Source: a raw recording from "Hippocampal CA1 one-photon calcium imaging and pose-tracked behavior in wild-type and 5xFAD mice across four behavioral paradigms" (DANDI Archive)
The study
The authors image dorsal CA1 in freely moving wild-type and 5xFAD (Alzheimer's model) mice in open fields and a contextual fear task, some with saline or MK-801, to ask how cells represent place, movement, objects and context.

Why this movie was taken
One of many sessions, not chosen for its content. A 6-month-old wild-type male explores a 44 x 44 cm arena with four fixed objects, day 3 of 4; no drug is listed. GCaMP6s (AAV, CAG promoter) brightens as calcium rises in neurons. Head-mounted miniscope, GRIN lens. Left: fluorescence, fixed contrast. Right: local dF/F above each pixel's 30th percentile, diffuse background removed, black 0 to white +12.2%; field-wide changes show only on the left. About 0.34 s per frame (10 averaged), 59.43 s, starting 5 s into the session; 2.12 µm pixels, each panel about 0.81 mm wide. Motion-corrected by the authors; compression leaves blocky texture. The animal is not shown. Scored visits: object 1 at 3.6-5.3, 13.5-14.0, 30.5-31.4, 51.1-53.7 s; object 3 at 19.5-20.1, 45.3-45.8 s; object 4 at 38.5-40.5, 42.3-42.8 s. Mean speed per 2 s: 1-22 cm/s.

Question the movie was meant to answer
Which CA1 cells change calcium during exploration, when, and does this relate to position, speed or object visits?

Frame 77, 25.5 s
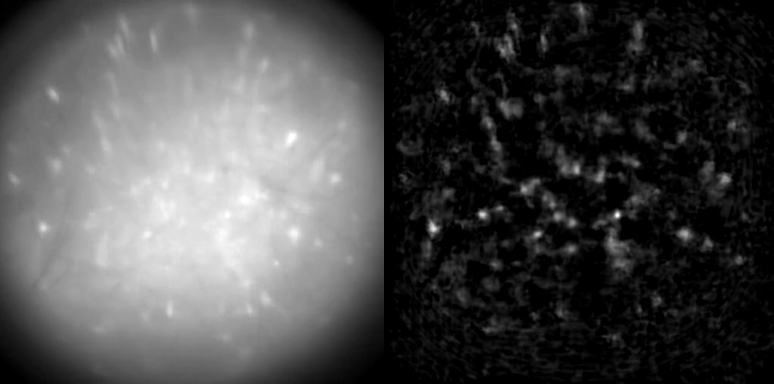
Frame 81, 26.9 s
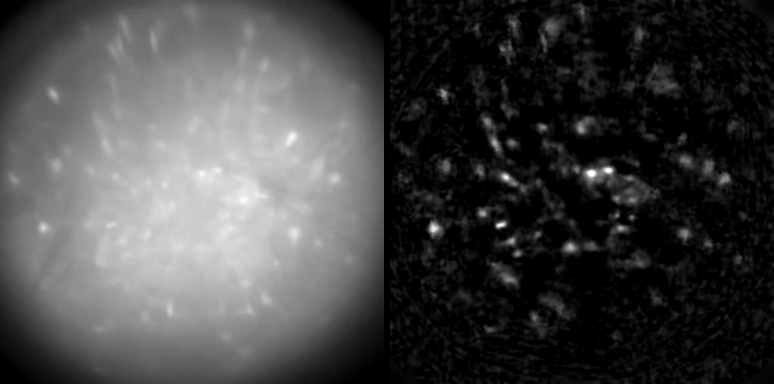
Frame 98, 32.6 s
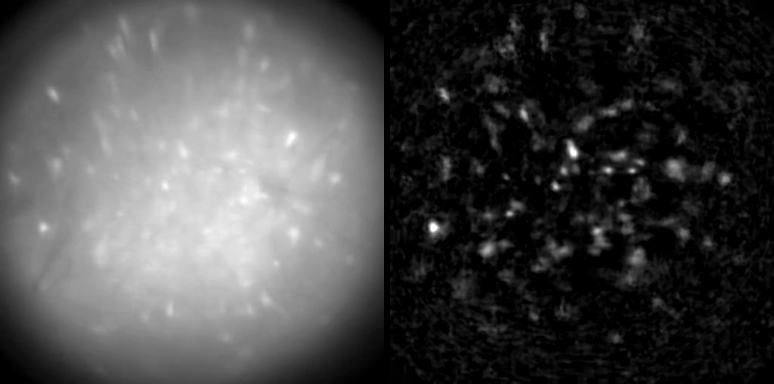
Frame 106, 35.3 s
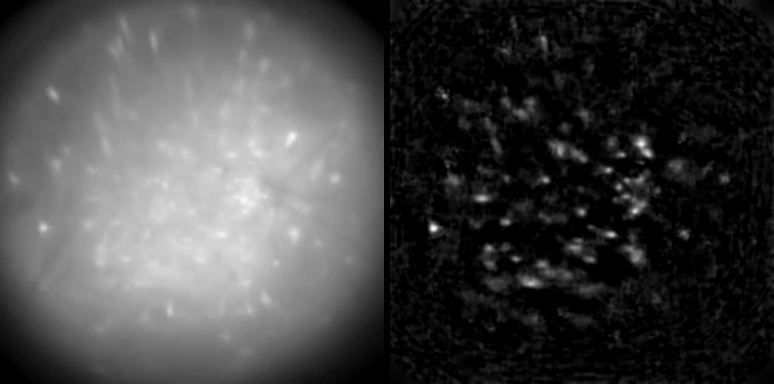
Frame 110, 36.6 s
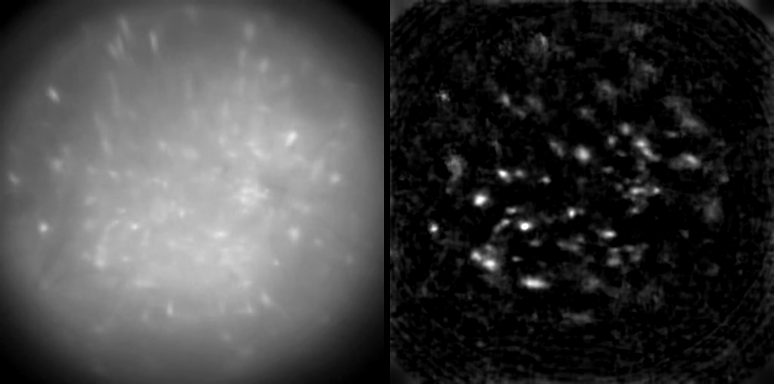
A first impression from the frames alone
A diffuse, ring-like domain stays lit for about 10 s after the fastest run. Seen: a hazy patch is present by 25.2-25.5 s, near the 22 cm/s run. At 26.9 s it looks like a broad annulus roughly 50-80 µm across. It stays in nearly the same place at 28.5, 30.6, 32.2 and 32.6 s, and at 35.3-35.6 s small bright points sit around its rim. It is larger and longer-lived than the soma-like transients around it, and no note explains it. Established: CAG is not neuron-selective, and locomotion can evoke slow astrocyte calcium signals over tens of micrometres. Inference: this could be an astrocyte territory or perivascular endfoot signal, a defocused soma (which can look annular), several cells around a vessel, or a vessel wall changing calibre. A glial signal in a recording treated as neuronal would matter for cell extraction.

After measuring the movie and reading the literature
Hazy glowing patch beside a vessel, cause unsettled
A blurry patch beside a blood vessel in a mouse's hippocampus really does glow slowly, but it lights up about 10 seconds before the fast run it was linked to and is not reliably a ring; overlapping blurred cells are the likeliest cause, though its slowness is not fully explained.

One-photon light through a GRIN lens projects a thick slab of CA1 onto one image, so sharp cells lie over blurred cells, neuropil and vessel shadows. Projection can therefore make haze from separate sources. Averaging ten frames cannot create a plateau of tens of seconds, but a 59 s excerpt limits what "long-lasting" and "recurs" can mean, and percentile dF/F and background subtraction can shift its level.

What cannot be settled comes first: the cell type is untested, and two checks went against a purely neuronal sum. Simulated independent cells gave plateaus with half-widths of 1.3-1.7 s (95th percentile 2.4 s) against 5.4 and 7.7 s measured, and on day 4 the local points did not predict the haze (cross-validated R2 -0.54).

The patch is real, in the processed panel and in ratios from the raw panel. Motion explains little, and an additive-background model keeps it. Its dimmest pixels outdo 300 of 300 random discs on day 3 and 99.7% on day 4.

The description fails in two ways. The patch steps up at about 14 s, ten seconds before the 22 cm/s bin, and stays up into rest. Speed correlations are within the null. Yet the dim pixels rose after 6 of 7 runs of at least 12 cm/s, p = 0.09 per clip, so a weak run link remains possible, for neurons or glia. The ring is not above random positions, and the outline changes from wedge to disc to points.

The patch is not unique: slow hazy sites turned up in 3 of 3 other movies, stronger in H02, weaker in H08, and here it ranks second in its own clip. Such sites tend to be statically bright. On day 3, local points explain 81% of the dim-pixel trace, 52% cross-validated, above distant points, though leaked haze may inflate this. I favour summed blurred neurons or neuropil, about 60%, probably driven together; a slow local source, perhaps astrocytic, about 28%. Vessel change is less likely, since vessel brightness varies far less and branches do not light, although vessel and patch correlate at 0.60. Part of the 36-42 s level may be optical, as the patch ratio opposes field brightness (r = -0.50).

The record mentions no such patch. The nearest paper opened is CNMF-E, which describes local out-of-focus, neuropil and vessel background. What is left is a two-day plateau at one site in one mouse, cause unknown. Rejected components, focal depths or GFAP/S100B histology would decide.

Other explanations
1) A slow local source (astrocyte territory, endfoot, or a slow neuropil/dendritic source) under neuronal points: about 28%. For: plateau longer than simulated cells, poor day-4 prediction from points, extreme lower envelope in 2 of 2 H09 clips; CAG is not neuron-specific (established knowledge; PMC8426581 abstract); lower envelope rose after 6 of 7 runs, p = 0.09 per clip. Against: onset at 14 s within about 2 s, raised during rest at 36-42 s, smaller (-0.45) after the 17 cm/s run, no vessel-following shape. Run link is also expected of neurons.
2) Single defocused soma as a ring: about 3%. Against: ring not significant, changing shape, unlike time courses.
3) Vessel calibre or blood absorption: about 4%. For: vessel and patch brightness correlate, r = 0.60 (frame-to-frame 0.36), and the vessel edge borders the patch. Against: vessel/background varies about 1-3% versus about 9% for patch/background; epoch-mean edge moves no more than 0.36 px (single-frame SD 0.49); branches do not light.
4) Motion, focus, background subtraction or display: about 5%. For: patch-to-surround ratio runs opposite to field brightness (r = -0.50 day 3, -0.31 day 4), and image contrast peaks at 37-41 s, so part of the 36-42 s level may be optical; patch/background correlates with vertical shift, r = 0.43. Against: the additive model keeps the 14-36 s plateau.
5) AAV calcium microwave: under 1%; published ones are 200-300 µm and travel at 5-25 µm/s.

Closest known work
Nearest, opened: PMC5871355 (CNMF-E): local fluctuations in microendoscopic data attributed to out-of-focus fluorescence, neuropil and vessel haemodynamics, on time scales similar to neurons. Same kind of signal; other data, and not a plateau of tens of seconds at one spot. Left as new: only that one site in one mouse shows such a plateau on two consecutive days, cause unknown.
PMC8893713 (opened): CA1 astrocyte GCaMP6f signals, larger in locomotion; two-photon, astrocyte-targeted, head-fixed.
PMC10278990 (opened): astrocyte calcium delayed several seconds after locomotion starts, somatosensory cortex; here the rise precedes the fastest run.
PMC11265795 (opened): CA1 microwaves after AAV-synapsin GCaMP; larger and travelling.
PMC11002016 (abstract only): individual astrocyte transients in freely moving mouse cortex; other region and optics.
PMC8426581 (abstract only): neuronal promoters compared with ubiquitous CAG.

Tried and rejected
Onset caused by the 22 cm/s run: rejected (rise at 14 s). General run link: not established (speed correlations -0.21 to 0.35 day 3 and -0.08 to 0.15 day 4, inside circular-shift nulls; run-triggered 6 of 7 up, p = 0.09 per clip with a 12 cm/s threshold chosen afterwards). Ring: not above random sites. Motion: small R2. Pure field-dip artefact: additive model keeps the plateau. Independent overlapping cells: simulated plateaus too short. A first registration script failed and was rerun. The 99.995 percentile in a check used windows picked from the patch itself; the window-maximised tests are preferred: there the patch ranks second of sites in the main clip and third on day 4. The site was chosen by the first reader, so its ranks are not those of a blind pick. My first draft said hazy sites of similar or larger amplitude occur in both other mice; H08's are in fact weaker (2.0%). No depth, histology or full-session data.

